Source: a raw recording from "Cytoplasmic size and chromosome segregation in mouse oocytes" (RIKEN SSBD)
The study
The authors artificially decrease or enlarge the cytoplasm of mouse oocytes, film them alongside controls through meiosis I, and ask whether cytoplasmic size affects the acentrosomal spindle and chromosome segregation.

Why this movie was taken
It is one of many recordings made to compare oocytes of different cytoplasmic size. The file name suggests it belongs to the data behind Figure 1C. Whether this oocyte is a control, halved or doubled was not recorded, and the 'L3' in the name is not explained. Left panel: confocal fluorescence, a maximum projection of 11 planes 4 µm apart, so depth is lost. The archive names no markers: green (EGFP) is probably spindle microtubules and magenta (mCherry) probably chromosomes, both inferred. Right panel: transmitted light, middle plane only. Field 53 µm, 0.119 µm per pixel. 199 frames, about 5.04 min apart, 0 to 998.3 min; the meiotic stage at time 0 is not recorded. 13 frames are missing and black. Whole-field jumps are probably the microscope re-centring. Images are smoothed, gamma 0.8, with fixed contrast per channel, so a weak channel can show mostly background; bleaching is uncorrected.

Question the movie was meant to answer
How do the spindle and chromosomes of this oocyte change in form, arrangement and position over the recording, and when, for comparison with oocytes of other cytoplasmic sizes?

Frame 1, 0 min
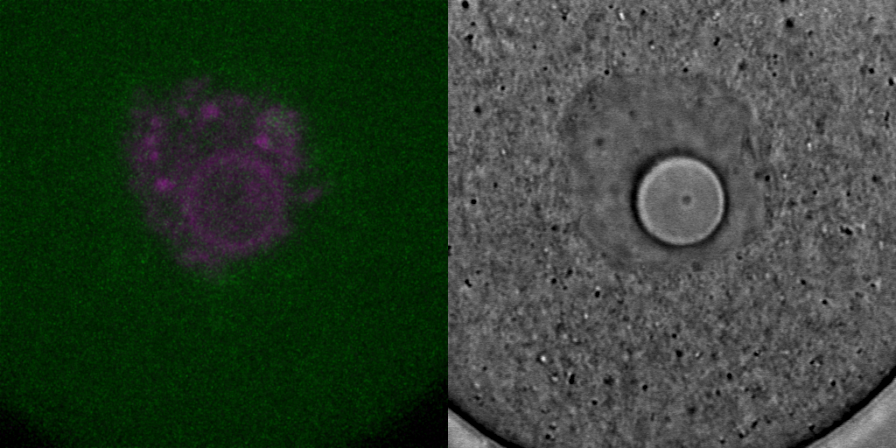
A fully grown mouse oocyte arrested in, or just leaving, prophase I keeps its paired homologous chromosomes in a large nucleus, the germinal vesicle. From other work, when meiosis resumes the envelope breaks down, the chromosomes condense, and microtubules nucleated near chromatin and from acentriolar microtubule-organising centres (there are no centrosomes) form first a ball, then a bipolar spindle. This spindle aligns the bivalents, moves to the cortex and segregates homologues into egg and small polar body. The experiment asks whether cytoplasmic volume alters these steps; this oocyte's size class is unknown, and its edge extends beyond the field.

Here the oocyte has not yet built a spindle. A granule-free nuclear territory about 23 µm wide still holds an intact, smooth nucleolus about 10 µm across. The probable chromatin marker rings this nucleolus, as in the surrounded-nucleolus state typical of competent oocytes, with further foci toward the nuclear periphery; no separate condensed bivalents are evident. The probable microtubule marker is diffuse, apart from a faint patch at the nuclear edge that may be an organising centre. The nuclear outline is uneven beside this patch, but the interior stays free of granules and the nucleolus is whole, so the envelope is most likely still closed. In other mouse oocytes dynein stretches organising centres along the envelope and into its invaginations before breakdown (PMC4501430); such pulling could deform the nucleus here, and an uneven outline alone does not show that breakdown is near.

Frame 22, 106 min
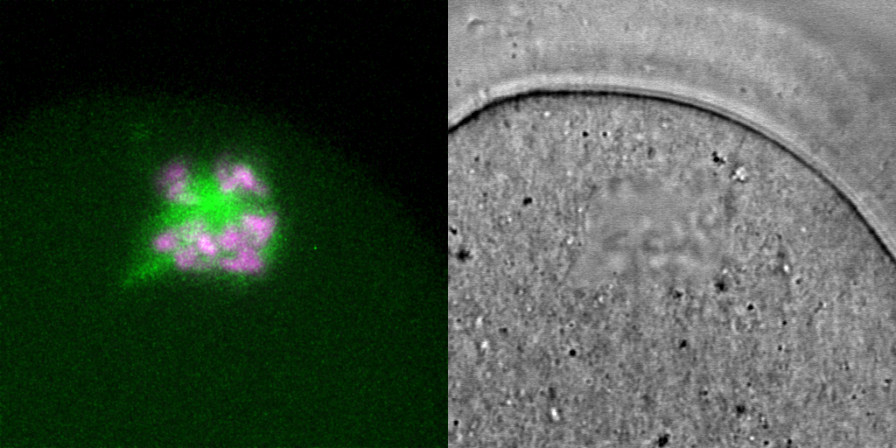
The oocyte has resumed meiosis, lost its germinal vesicle and begun building a spindle. Until 66 min the nucleus keeps a sharp boundary and a nucleolus about 10 µm across, although chromatin is already gathering into strands from about 50 min. Breakdown falls between 66 and 71 min: the boundary blurs, the nucleolus shrinks to about 6 µm, and by 76 min it has largely dispersed. The chromatin's projected area falls from about 350 to 160 µm² over these ten minutes as it condenses into bright threads, densest around the nucleolar remnant. In other oocytes CDK1 drives these changes.

A small microtubule focus, probably an organising centre, lies about 11 µm from the chromatin at 55 min, 2 µm away at 61 min, and a focus sits among the chromosomes at 66–76 min, suggesting that it is drawn in from the cytoplasm. By 91 min a central microtubule mass is growing inside a compact chromosome cluster, and its signal rises several-fold by 106 min, consistent with chromatin-driven (Ran-GTP) nucleation plus recruited organising centres. One microtubule bundle projects outward, but no two poles are evident. Meanwhile the chromatin's distance from the visible cortex falls from over 25 µm at 55 min to about 14 µm, starting before breakdown; movement of the nucleus and oocyte rotation could both contribute.

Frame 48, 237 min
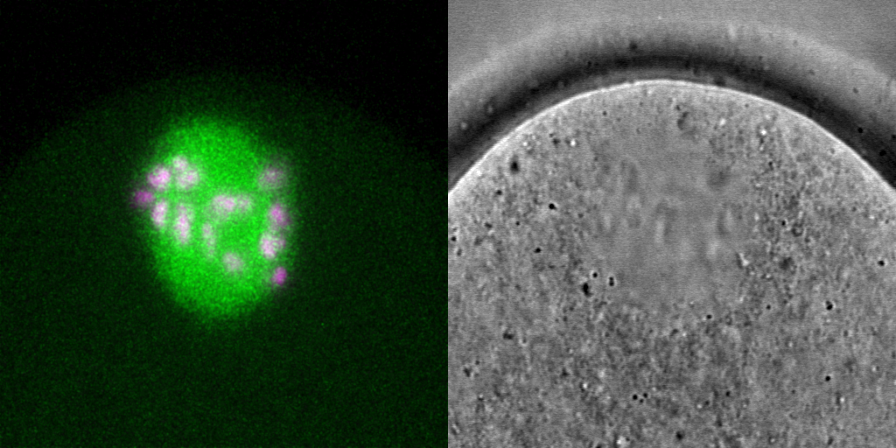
The oocyte is turning its microtubule ball into a bipolar spindle and beginning to sort its bivalents toward the middle. By 126 min the outward bundle has merged or gone, and the microtubules form a ball with chromosomes pushed apart over its surface. The ball is about 26 µm long at 151 min but rounder at 171–197 min. Either this elongation was unstable, or the spindle tilted toward the optical axis, which the projection would hide.

Until 207 min chromosomes lie all around the mass, including its ends. Between 217 and 227 min both ends clear, and by 237 min a blunt barrel about 24 by 18 µm carries its bivalents in a broad, loose central band, resembling the prometaphase belt that forms as chromosomes congress along the spindle surface in other mouse oocytes (PMC12457643). Several are stretched along the long axis, perhaps an early sign of biorientation, but no tight plate exists. Kinesin-5 and MTOC sorting probably drive bipolarisation. The spindle's near end lies about 5 µm from the cortex mainly through growth; its centre is about 16–17 µm away, after up to 18–19 µm at 151 min, so migration is not evident.

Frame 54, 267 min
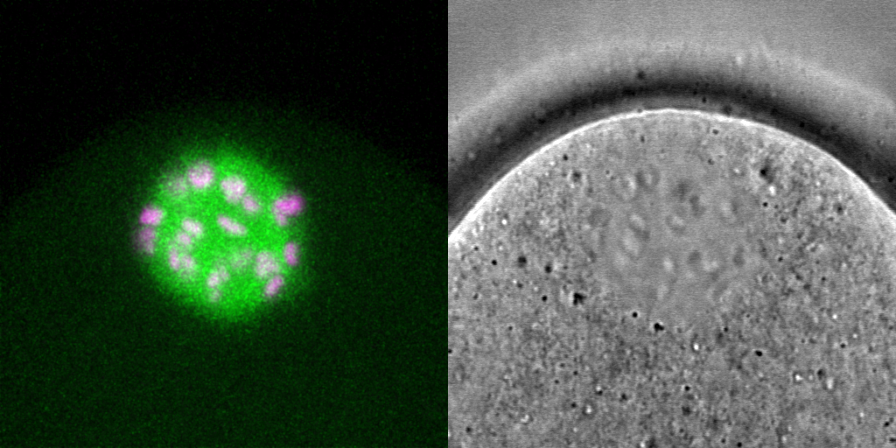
The spindle has most likely swung its axis toward the line of sight rather than lost its bipolarity. Until 252 min the microtubule mass stays elongated, with bivalents in a broad band and several drawn out along the long axis. From 257 min it looks rounder and the bivalents spread into the formerly clear cortical end. By 267 min its apparent length has dropped from about 24 to 20 µm, while its width holds near 18 µm.

The transmitted-light plane now shows many separate bivalents in focus together across the granule-free zone, mostly as short ovals. Stretched bivalents in a central belt, viewed nearly end-on, would look like this. A real return to a ball is still possible, because the projection hides depth. Spindle tilt within the cytoplasm and rotation of the whole oocyte would look alike here.

This makes tilt a stronger explanation for the rounder shape at 171–192 min too. The spindle centre remains about 15–16 µm from the visible cortex, so migration is still not evident, and tight alignment cannot be judged from this view.

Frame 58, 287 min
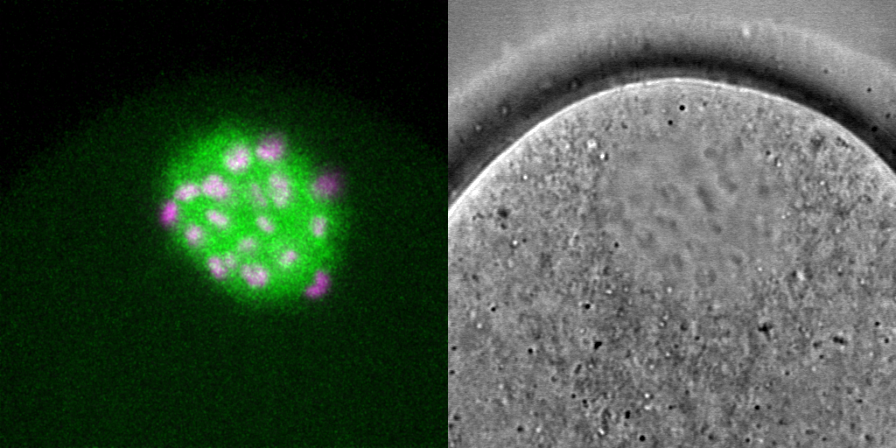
The oocyte remains in prometaphase, with its bivalents dispersed rather than gathered into a plate. By 287 min roughly 18 chromosome foci can be separated, close to the 20 bivalents of a mouse oocyte, and none shows homologues parting. They are scattered across the microtubule mass, and three at its edge partly protrude beyond the microtubule signal, so these probably sit on the spindle surface with incomplete or changing kinetochore attachments.

From 277 min the mass looks oblong again, about 24 by 19 µm, and several central bivalents, like many of the ovals in transmitted light, lie along its new long axis. The spindle therefore probably has some in-plane tilt. This weakens my earlier nearly end-on explanation: chromosomes scattered along this axis make a genuinely loosened belt more plausible, though the projection still mixes depths.

Spindle and cortex shift largely together, leaving the spindle centre about 16 µm from the visible cortex, so whole-oocyte drift or re-centring explains this better than migration.

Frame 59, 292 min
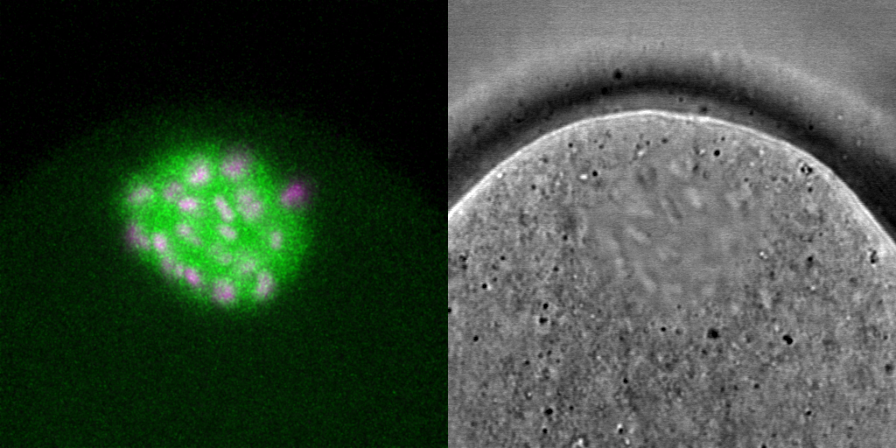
The spindle stays in prometaphase, with its bivalents still spread through a blunt microtubule mass of about the same size. Most chromosomes keep the same neighbours, so there was little wholesale reshuffling in these five minutes. About 20 foci can now be counted, matching the expected 20 bivalents, and homologues remain together.

Local adjustments continue at the edge. The bivalent that protruded at the spindle's lower flank now overlaps the microtubule signal, and the one on the opposite side has dimmed and overlaps it more, while a third remains outside. Microtubule capture, probably by kinetochores or chromokinesins on the arms, could draw them inward, but a slight tilt would look similar. Several central bivalents, one more clearly drawn out than before, lie along the spindle's long axis, consistent with tension but not proof of biorientation.

The spindle centre now appears 13–14 µm from the cortex. Because the cytoplasmic granules and the oocyte outline changed at the same time, rotation or a focus shift is likelier than migration.

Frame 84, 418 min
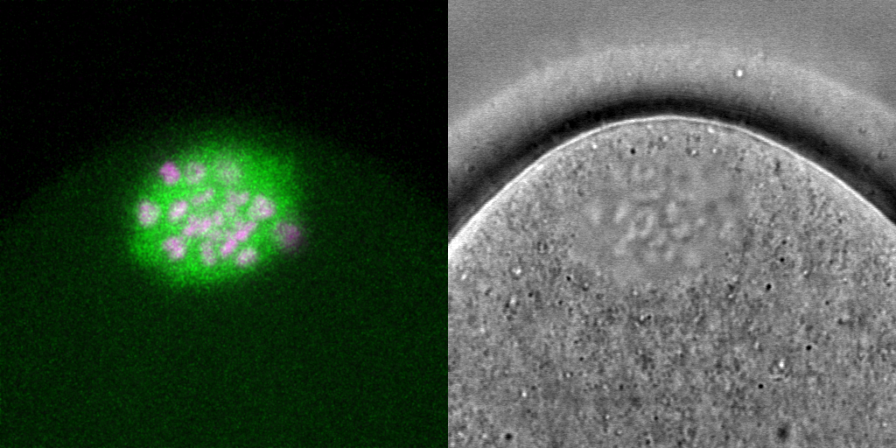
The spindle stays bipolar while its apparent axis swings, and its bivalents remain in a loose prometaphase-like belt. At 313, 353 and 378 min both ends are largely free of chromosomes and the spindle reaches up to about 23 µm; at 333 and 398 min it looks round, about 18–20 µm, with bivalents across its face. This reversible alternation fits a tilting spindle or rotating oocyte better than repeated collapse, so it weakens my 287 min suggestion that the belt had truly loosened.

In the more side-on views, the protruding bivalents sit on the flanks near the equator, not at the poles, suggesting a surface belt not yet fully drawn inward. By 418 min several central bivalents are drawn out along a new oblique axis, consistent with kinetochore tension, but there is no tight plate and homologues have not parted.

The spindle centre lies about 12 µm from the visible cortex from 380 to 418 min, down from about 15 µm at 313 and 353 min. Over the same period the cortex above it becomes more curved, its radius falling from about 31 to 27 µm. This may be early migration with local cortical bulging, though rotation of a non-spherical oocyte could mimic both.

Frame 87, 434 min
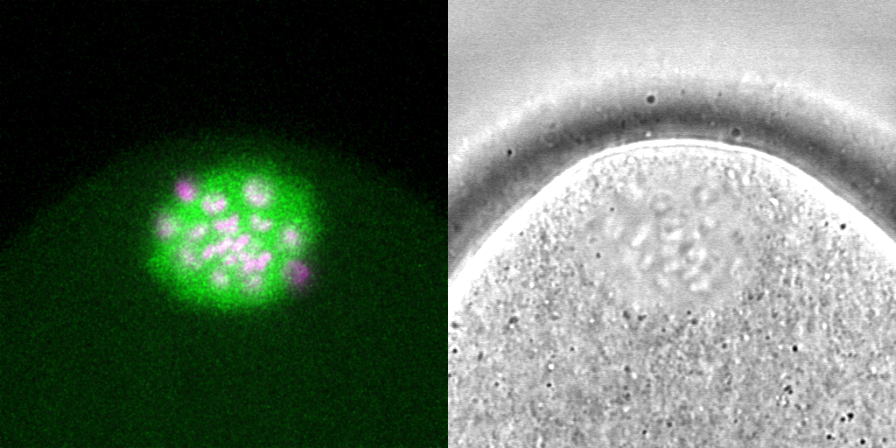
The spindle remains in prometaphase, and these 15 minutes bring bivalent jostling rather than alignment. Its size (about 20 by 17 µm) and roughly 11 µm distance from the visible cortex barely change. The oocyte and spindle shift together, so no further migration is evident.

Two bivalents stay outside the main microtubule signal on opposite flanks, about 16 µm apart. The line between them runs roughly across the direction in which many central bivalents are stretched, supporting a wide equatorial belt on the spindle surface. A third edge bivalent fades, protrudes at 429 min, then overlaps the microtubules again, which could be unstable capture or movement in depth.

Several peripheral bivalents look like rings about 3 µm across, notably one toward the cortex from 424 min. Bivalents with chiasmata on both sides of the centromere can form rings, but an end-on view may look similar. Central bivalents look drawn out instead, consistent with kinetochore tension. There is no tight plate or homologue separation, so anaphase has not begun.

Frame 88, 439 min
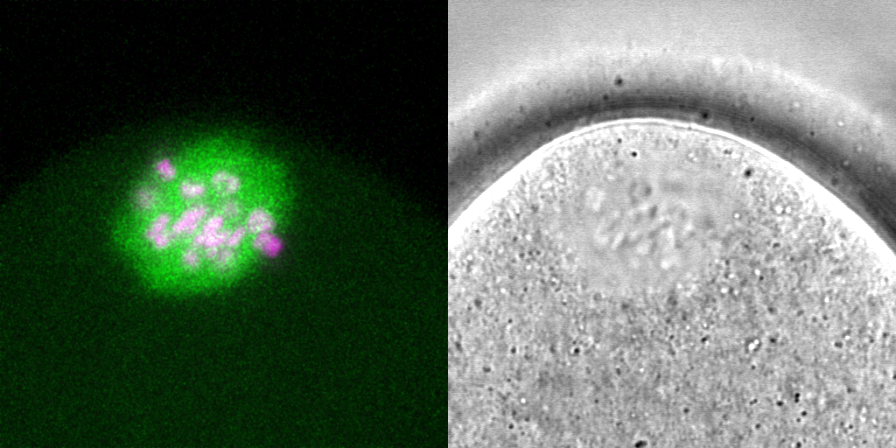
The spindle may have tilted slightly back toward a side view, and its bivalents still form a loose prometaphase belt. It is oblong, about 21 by 17 µm against 20 by 17 µm five minutes earlier, and both ends along its oblique long axis are largely free of chromosomes. Most peripheral bivalents, including the ring toward the cortex, keep their neighbours, so they were probably carried along with the spindle rather than reshuffled.

The two outermost bivalents remain on opposite flanks, about 16 µm apart across the axis, which strengthens the reading of a wide equatorial belt. Several central bivalents lie along the axis and look thicker and closer together, with fewer separable foci. Congression could cause this, but overlap in the projection after a small tilt is likelier so soon. The flank bivalents have not been drawn in, and homologues have not parted.

The spindle centre stays about 11–12 µm from the visible cortex while oocyte and spindle shift together, so no migration is evident.

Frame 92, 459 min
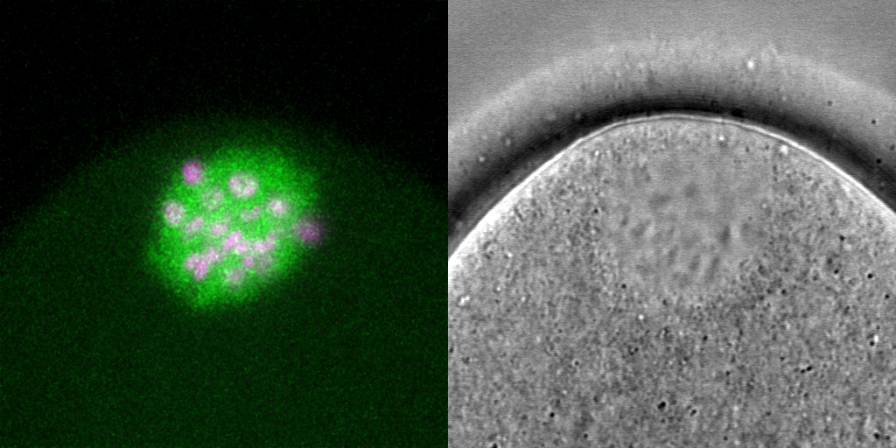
The spindle is still in prometaphase, and the closer grouping of bivalents at 439 min did not develop into a plate. Drawn-out central bivalents remain conspicuous at 444 min, but from 449 min the chromosomes spread from about 10 to 12 µm deep. The microtubule mass barely changes meanwhile, staying oblong at about 21 by 16–17 µm. A tilt too small to shorten the spindle visibly, or slight loosening of the belt, could each explain this; it is not lasting congression.

The two outer bivalents stay about 16 µm apart on opposite flanks. One overlaps the microtubules at 449 min and then protrudes again, while the other repeatedly dims, suggesting movement in depth or unstable capture. The ring-shaped bivalent toward the cortex persists. Many transmitted-light ovals lie roughly across the line joining the flank bivalents, consistent with kinetochore tension along the spindle axis; homologues have not parted.

The spindle centre is now about 13 µm from the visible cortex, weakening my 418 min suggestion of early migration: rotation or focus changes could explain both shifts.

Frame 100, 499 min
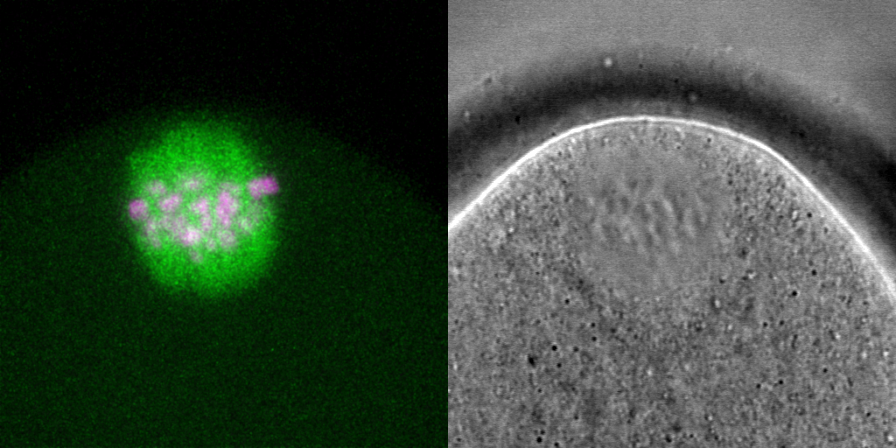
The spindle is still bipolar and has most likely swung back into side view, which shows its bivalents in the clearest equatorial belt so far. At 464 min it lies obliquely, and from 474 to 484 min it looks round, about 19–20 µm across, with bivalents spread over its face. By 494 min it is about 22 by 18 µm, with broad chromosome-free regions at both ends. So large a change within ten minutes fits tilt better than rapid congression, and the belt persists at 499 min.

The belt is still about 10 µm deep, so this is not a tight metaphase plate. Many bivalents are drawn out toward the poles, consistent with kinetochore tension. The two rows suggested at 494 min probably reflect a tilted belt rather than parting homologues, because chromosomes fill the middle again at 499 min.

Bivalents still protrude at both flanks, though the identity of one is uncertain because an earlier protruding bivalent faded by 474 min. The centre's distance from the visible cortex fluctuates between about 10 and 15 µm, so sustained migration is not evident.

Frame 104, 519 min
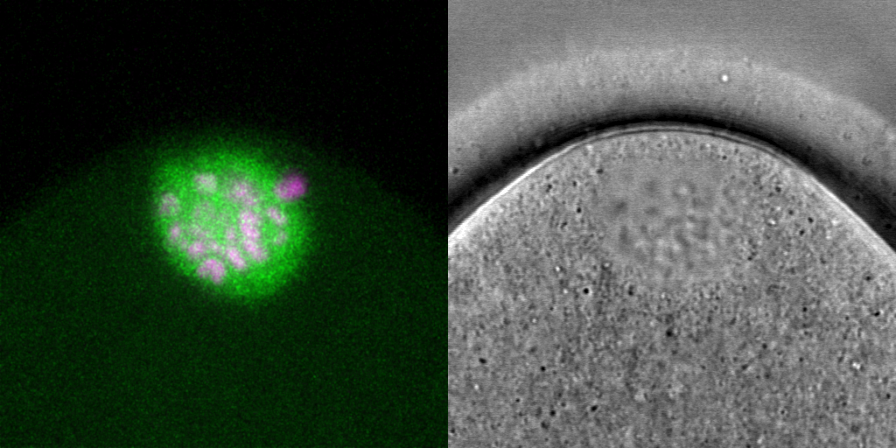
The spindle has most likely tipped its axis back toward the line of sight, opening the equatorial belt of bivalents into a nearly end-on view. The belt begins to spread by 504 min. By 509 min, bivalents occupy the formerly clear cortical end, and the microtubule mass looks rounder, roughly 19 µm across. So fast a reversal fits tilt better than true loss of alignment, although some loosening cannot be excluded.

At 514–519 min, many bivalents surround an off-centre area about 5 µm wide with few chromosomes. This resembles the hollow prometaphase belt described in other mouse oocytes, with chromosomes around the spindle surface, but the ring is uneven and crowded on one side.

The bivalent that protruded on one flank throughout now lies almost wholly beyond the main microtubule signal, still about 8 µm from the spindle centre, so it has not been drawn in. The opposite one now overlaps the microtubules. Homologues have not visibly parted, and the centre stays 10–12 µm from the cortex, so no migration is evident.

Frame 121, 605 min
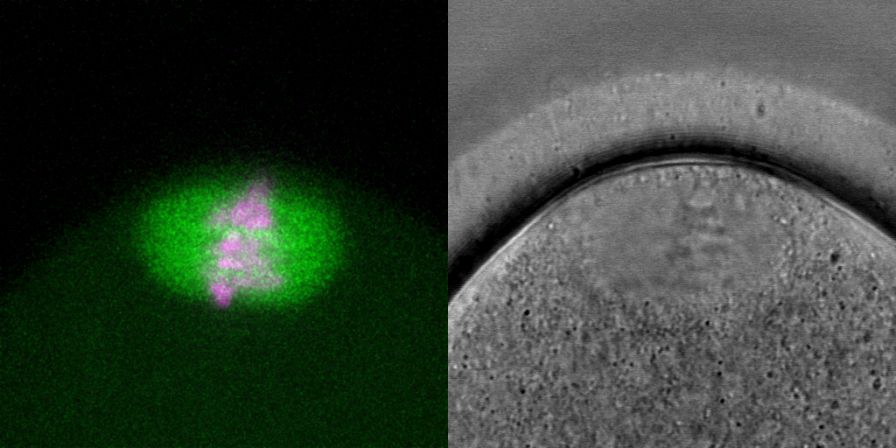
The spindle has become longer and slimmer, and its bivalents form the most compact equatorial belt so far. It narrows from about 17 to 15 µm between 509 and 545 min while tilting back toward side view, then lengthens further. From 575 to 605 min it stays in its longest steady side view yet, with chromosome-free regions at both ends. It is now about 25 by 15 µm, against 22 by 18 µm at 494 min. Tilt could explain the added length but not readily the narrowing, so the spindle is probably being reshaped, perhaps as microtubules bundle and poles focus, although both ends remain blunt.

The belt is about 10–12 µm deep at 575–585 min, narrows to 7–8 µm at 600 min and is 8–9 µm at 605 min. This suggests real but incomplete congression, although a truer side view could cause part of so quick a change. Bivalents still protrude slightly on both flanks, but about 14 µm apart rather than 16, as the spindle narrows. Homologues have not parted, so this is late prometaphase approaching metaphase.

The spindle centre lies about 9–10 µm from the visible cortex and its axis runs roughly parallel to it. Since 237 min it has come some 6–7 µm nearer. An approach kept up this long is probably more than jitter and may be slow migration, but rotation could contribute and no pole clearly leads.

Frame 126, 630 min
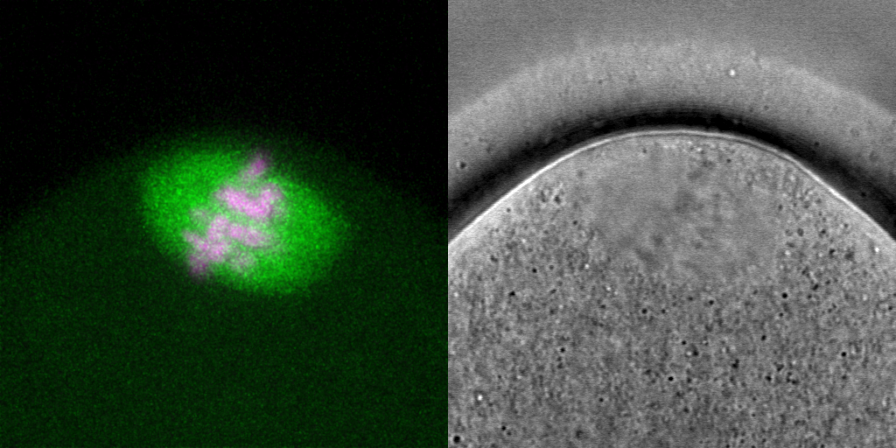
The spindle holds its bipolar form, but its bivalents have not tightened into a metaphase plate. It remains about 25 by 15–16 µm, supporting real slimming since 494 min, with blunt, chromosome-free ends. The belt is still roughly 9–10 µm deep, so the narrowing seen by 605 min has stalled or partly reflected the viewing angle.

At 620–630 min, several bivalents are drawn out in parallel along the spindle axis with microtubules between them, consistent with biorientation under kinetochore tension; homologues have not parted. The cortex-side bivalent projects further at 610–625 min and remains outside at 630 min. The opposite one now lies at the spindle edge and is dimmer, perhaps from movement in depth.

The spindle centre stays about 10–11 µm from the visible cortex. Its axis tilts at 610–615 min, relaxes, then tilts again, bringing one end nearer the cortex at 630 min. This looks like rocking, not yet pole-led migration. The curvature of the cortex above it does not change measurably, so the oocyte is not starting to bulge toward a polar body.

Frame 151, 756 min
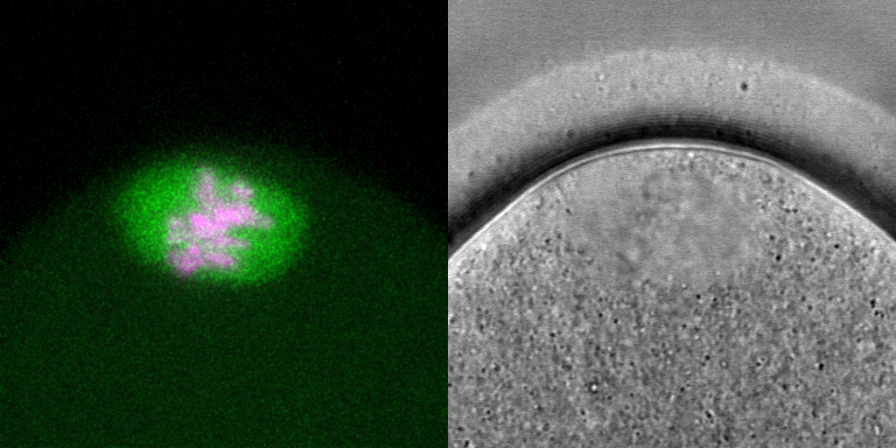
The spindle briefly organises its bivalents into the tightest equatorial band so far, but does not hold it in view or enter anaphase. The belt is still about 11–12 µm deep at 650–671 min, then narrows to 7 µm at 696 min and 8–9 µm at 736 min. The spindle stays about 25 by 15 µm throughout, and the transmitted-light plane also shows a narrow column of bivalents. This supports real congression to near-metaphase, by balanced kinetochore pulling and chromokinesin forces, although a truer side view could help.

By 756 min bivalents spread over about 12 µm and the spindle appears slightly shorter (about 23 µm). Tilt is likelier than lost alignment, but loosening cannot be excluded. The cortex-side bivalent, outside until 671 min, now overlaps the microtubules, consistent with late capture or movement in depth.

Homologues have not parted about 11.5 h after probable envelope breakdown, late compared with many mouse oocytes; the checkpoint may be unsatisfied. The centre remains about 9–10 µm from the visible cortex, without clear migration.

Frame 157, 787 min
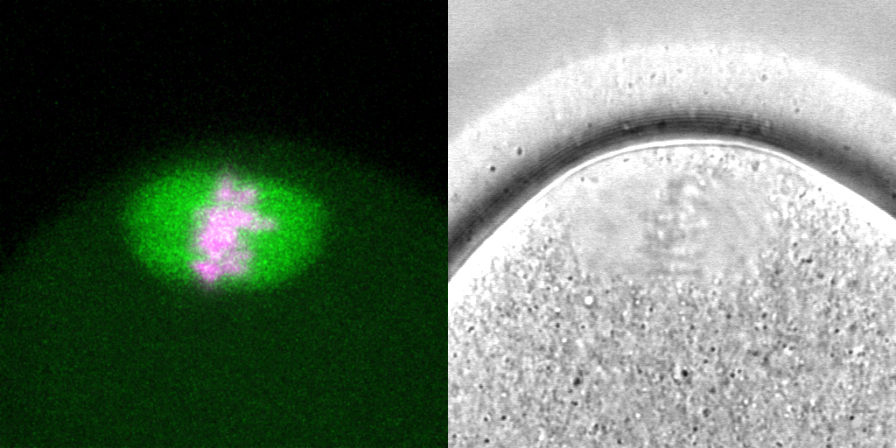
The spindle regains a compact equatorial band, so the spreading at 756 min was more likely a changed viewing angle than lasting loss of alignment. Bivalents still span about 12–13 µm at 766 min, form an oblique band at 776 min, and by 787 min lie mostly within about 8 µm. The spindle stays about 23–24 by 15–16 µm throughout. A tilt of only about 20° could widen a plate 14 µm across this much while barely shortening the spindle. Some chromosome oscillation remains possible.

The transmitted-light plane agrees, its scattered ovals giving way to a central column by 781–787 min. Alignment is still incomplete: one bivalent extends toward a pole, and another protrudes slightly at the flank away from the cortex. Homologues remain together about 12 h after probable envelope breakdown. The checkpoint may still be restraining APC/C, but this movie does not report its activity.

The spindle still lies parallel to the cortex, its centre about 10 µm away, with no clear migration.

